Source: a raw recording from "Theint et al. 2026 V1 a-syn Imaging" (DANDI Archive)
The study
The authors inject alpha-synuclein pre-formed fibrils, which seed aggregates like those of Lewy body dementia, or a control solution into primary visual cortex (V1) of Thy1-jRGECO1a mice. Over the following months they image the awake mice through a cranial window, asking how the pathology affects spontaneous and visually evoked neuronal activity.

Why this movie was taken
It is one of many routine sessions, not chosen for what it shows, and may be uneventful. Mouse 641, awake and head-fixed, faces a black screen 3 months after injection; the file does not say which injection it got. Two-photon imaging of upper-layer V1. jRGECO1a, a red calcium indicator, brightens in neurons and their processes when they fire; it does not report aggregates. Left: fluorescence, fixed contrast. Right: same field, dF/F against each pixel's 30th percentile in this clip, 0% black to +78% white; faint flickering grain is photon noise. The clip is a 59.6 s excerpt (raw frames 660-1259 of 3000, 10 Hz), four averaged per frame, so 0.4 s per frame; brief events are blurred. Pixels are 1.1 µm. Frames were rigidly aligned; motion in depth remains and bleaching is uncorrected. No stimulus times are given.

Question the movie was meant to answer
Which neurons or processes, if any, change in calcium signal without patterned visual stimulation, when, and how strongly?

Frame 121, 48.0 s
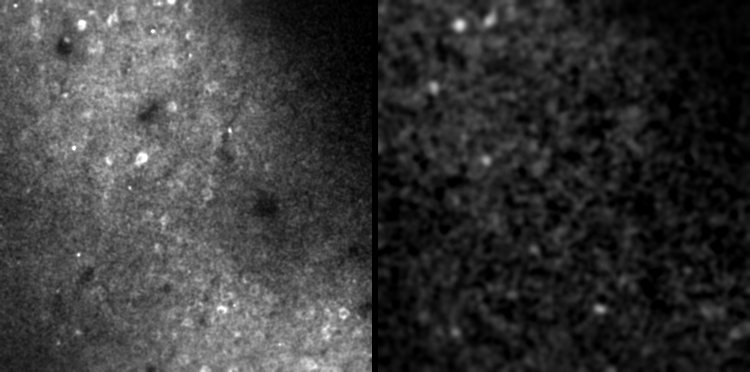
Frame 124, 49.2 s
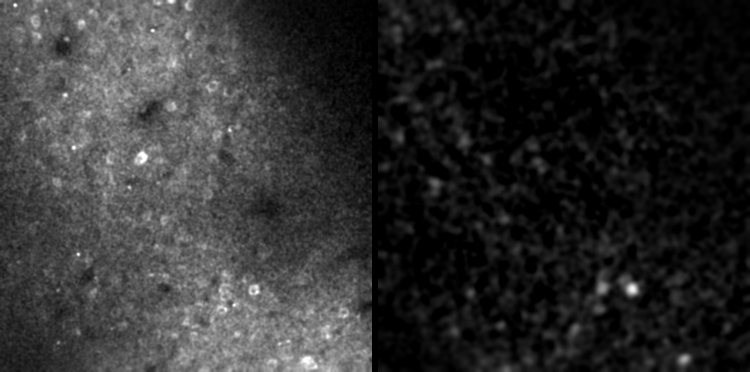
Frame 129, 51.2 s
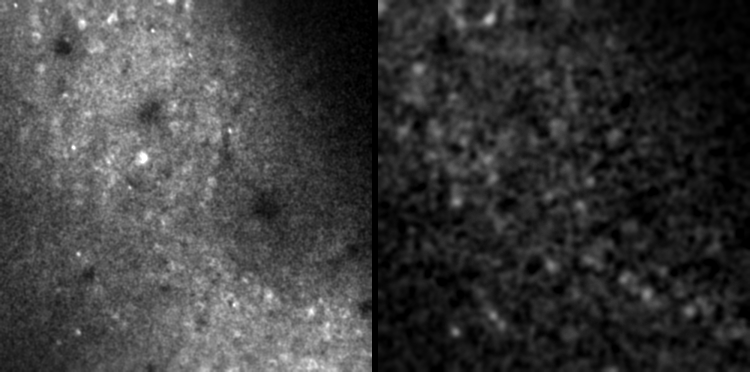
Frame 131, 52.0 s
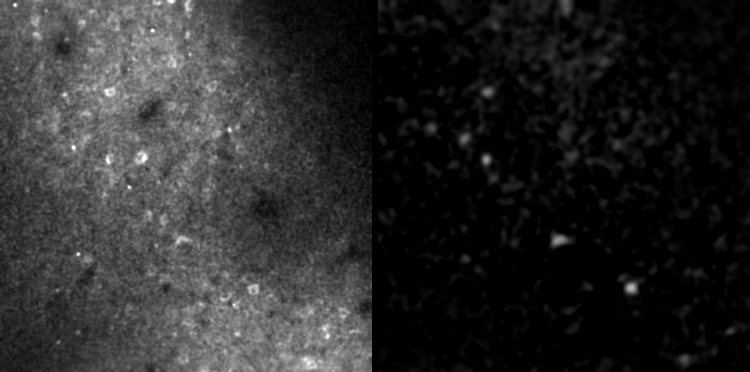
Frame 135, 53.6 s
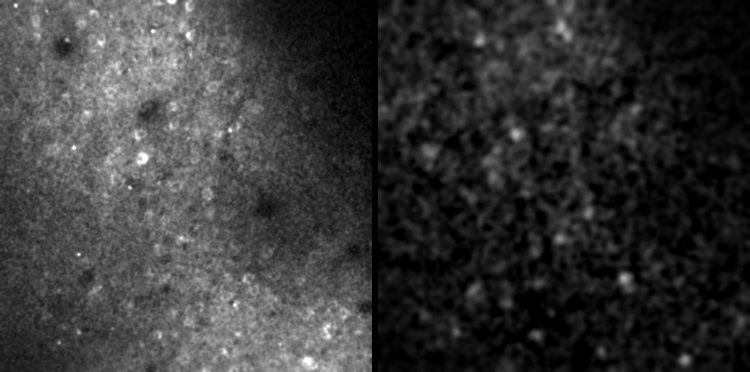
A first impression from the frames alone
A micro-cluster of adjacent neurons takes turns firing late in the clip. Frames: several events the notes assign to 'a soma at the lower region's upper edge' come from at least three slightly offset bodies. The pair's lower cell is active at 49.2 and 51.6-52.4 s. A body just up-left of it is raised at 47.6, 53.6 and 59.6 s. A body just beside it is at the limit at 56.0 s and strong at 57.6 s. At 51.2 s the second and third are moderately raised, one frame before the pair cell saturates. In the sheets before 38 s mostly the pair cell stands out. Known: jRGECO1a clears in a few tenths of a second, so each return needs new spikes or a focus change. Inference: a local subnetwork with alternating rather than simultaneous activity, through recurrent excitation or mutual inhibition. Touching somata also cross-contaminate, so the alternation needs unmixing.

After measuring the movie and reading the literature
Three neighbouring neurons: no reliable turn-taking
Three nerve cells lying about 15 µm apart in one mouse's visual cortex flash at separate times, but turn-taking is not shown to exceed chance in this minute, and two of them overlap in 3 of 8 episodes.

The first reader proposed that three touching neurons take turns firing late in the clip, as a small network. The cells are real, 3 of 3. The turn-taking is not shown, and the tests that would settle it, on all 3000 frames at 10 Hz, could not be run here.

Two rings, A and B, and an irregular body, C, lie 14-16 µm apart. They brighten separately and, for A and B, together. They are not one cell sliding about: lateral movement is at most 0.3 pixel. Published half-decay of this mouse line's indicator is 110-180 ms, so separate peaks imply separate spiking (inference).

Some measurements favour the reader. C overlaps A or B in 0 of its 7 episodes. In the late window A-C is the most negative of all near pairs, with an unmixed P of 0.02. But the window was picked by eye, and correction for that leaves P between 0.18 and 0.82. A quarter of random trios of late-active cells also never overlap. In the mouse's gratings recording B and C are once raised together; A is silent there, so that movie says nothing about A.

A and B do the opposite of turn-taking: they overlap in 3 of 8 A episodes, including 49.6 s in the late window. Their correlation of about +0.5 exceeds every circular shift and is the highest of 62 near pairs. A field-wide event at 39.2 s, with 20 of 125 regions active, contributes, but +0.24 to +0.39 remains without it and without population activity. Spilled light is a partial worry: A's outer half rises 13-32% at some of B's bright frames, though 8 isolated cells show no leak at that distance. The test can see turn-taking: it flags 99% of planted whole-clip rotations, but only 70% of late ones.

Nor does activity start late: all three fire earlier, and none is significantly concentrated after 47 s, although 78% of C's signal falls there.

Each frame averages 0.4 s of raw data and the excerpt is 60 of 300 s. Averaging could hide faster alternation; excerpting makes late runs by chance easy. Coarser bins leave A-B unchanged.

The ordinary reading is three sparse neurons, two positively correlated in this clip. What drives that pair is untested. Stronger spontaneous correlation between near pairs in awake V1 is known (PMC4338011), so nothing is left as new. The preprint could not be opened and the injection is not stated.

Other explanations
1. True alternation by local inhibition, about 6%. For: 0 of 7 C episodes overlap A or B; late A-C and B-C negative. Against: A overlaps B in 3 of 8 episodes; window-corrected P≥0.18; B and C raised together once in the gratings movie.

2. One cell whose image moves, about 1%. Against: A and B visible together, shift ≤0.3 px, structures present in a second movie.

3. Depth motion changing which cell is in focus, about 5%, for A's weakest events only. Against: frame quality near normal, static spots weakly related to traces (|r|≤0.26). Local tilt untested.

4. Light contamination as the main cause of A-B, about 10%. For: small spacing, A's outer half up 13-32% at B's frames 15, 42, 102 and 105, and lower r with outer halves (+0.24 to +0.30) than unmixed (about +0.40) after population removal. Against: 1% and 6% at frames 5 and 130, and no leak around 8 isolated cells. Out-of-plane light untested.

5. Alpha-synuclein effect: untestable, injection not given and aggregates not reported.

The percentages concern different parts of the observation.

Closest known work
Nearest: PMC4338011 (opened). Awake mouse V1, spontaneous calcium activity: mean pair r=0.023, strongest for nearby pairs and weaker with distance. Same: near pairs can be the most correlated, as A-B. Differs: another indicator, no fibril injection, averages over 26,350 pairs. Nothing is left as new beyond one example; the apparent turn-taking is not established.

PMC4974656 (opened): tuning similarity in mouse V1 falls with distance, length constant 38 µm. Differs: tuning, not spontaneous timing.

PMC5078743 (opened): weak minicolumn-scale clustering of orientation preference, spacing about 15 µm. Differs: tuning.

PMC10774145 (opened): stimulated ensembles can activate cells within 30 µm, though compact cotuned ensembles give net suppression at all distances. So it does not decide for or against local inhibition here.

PMC8643497 (opened): fibril-seeded mice, somatosensory cortex; pair correlation unchanged at rest, raised during whisking. Differs: area, indicator, 9 months.

PMC6181368 (opened): Thy1-jRGECO1a half-decay 110-180 ms.

PMC11934222 (abstract only): anticorrelated subsets in nonREM sleep. Differs: rat frontal cortex.

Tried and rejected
- Onset-order switching: 14 switches against 13.8 expected, late 6 against 5.8. Its positive control failed (0.3% detection), so it carries no weight; replaced by a check.
- Frames with two or more active against shifts: 2 against 1.5, late 0 against 1.1, P=0.22. No control; not decisive.
- C leading B (51.2 then 51.6 s): lagged r between -0.21 and +0.02, no peak at C leading.
- Late A-C anticorrelation as a finding: window chosen by eye, fails correction.
- Averaging as the source of A-B: coarser bins give A-B +0.59 (0.8 s) and +0.57 (1.6 s) against +0.53 at 0.4 s, so A-B hardly depends on bin width in this range. Bins finer than 0.4 s cannot be tested; averaging could hide alternation faster than that and make it look simultaneous.
- Gratings movie as a test of A-B and A-C, which my first draft used: withdrawn, A is silent there.

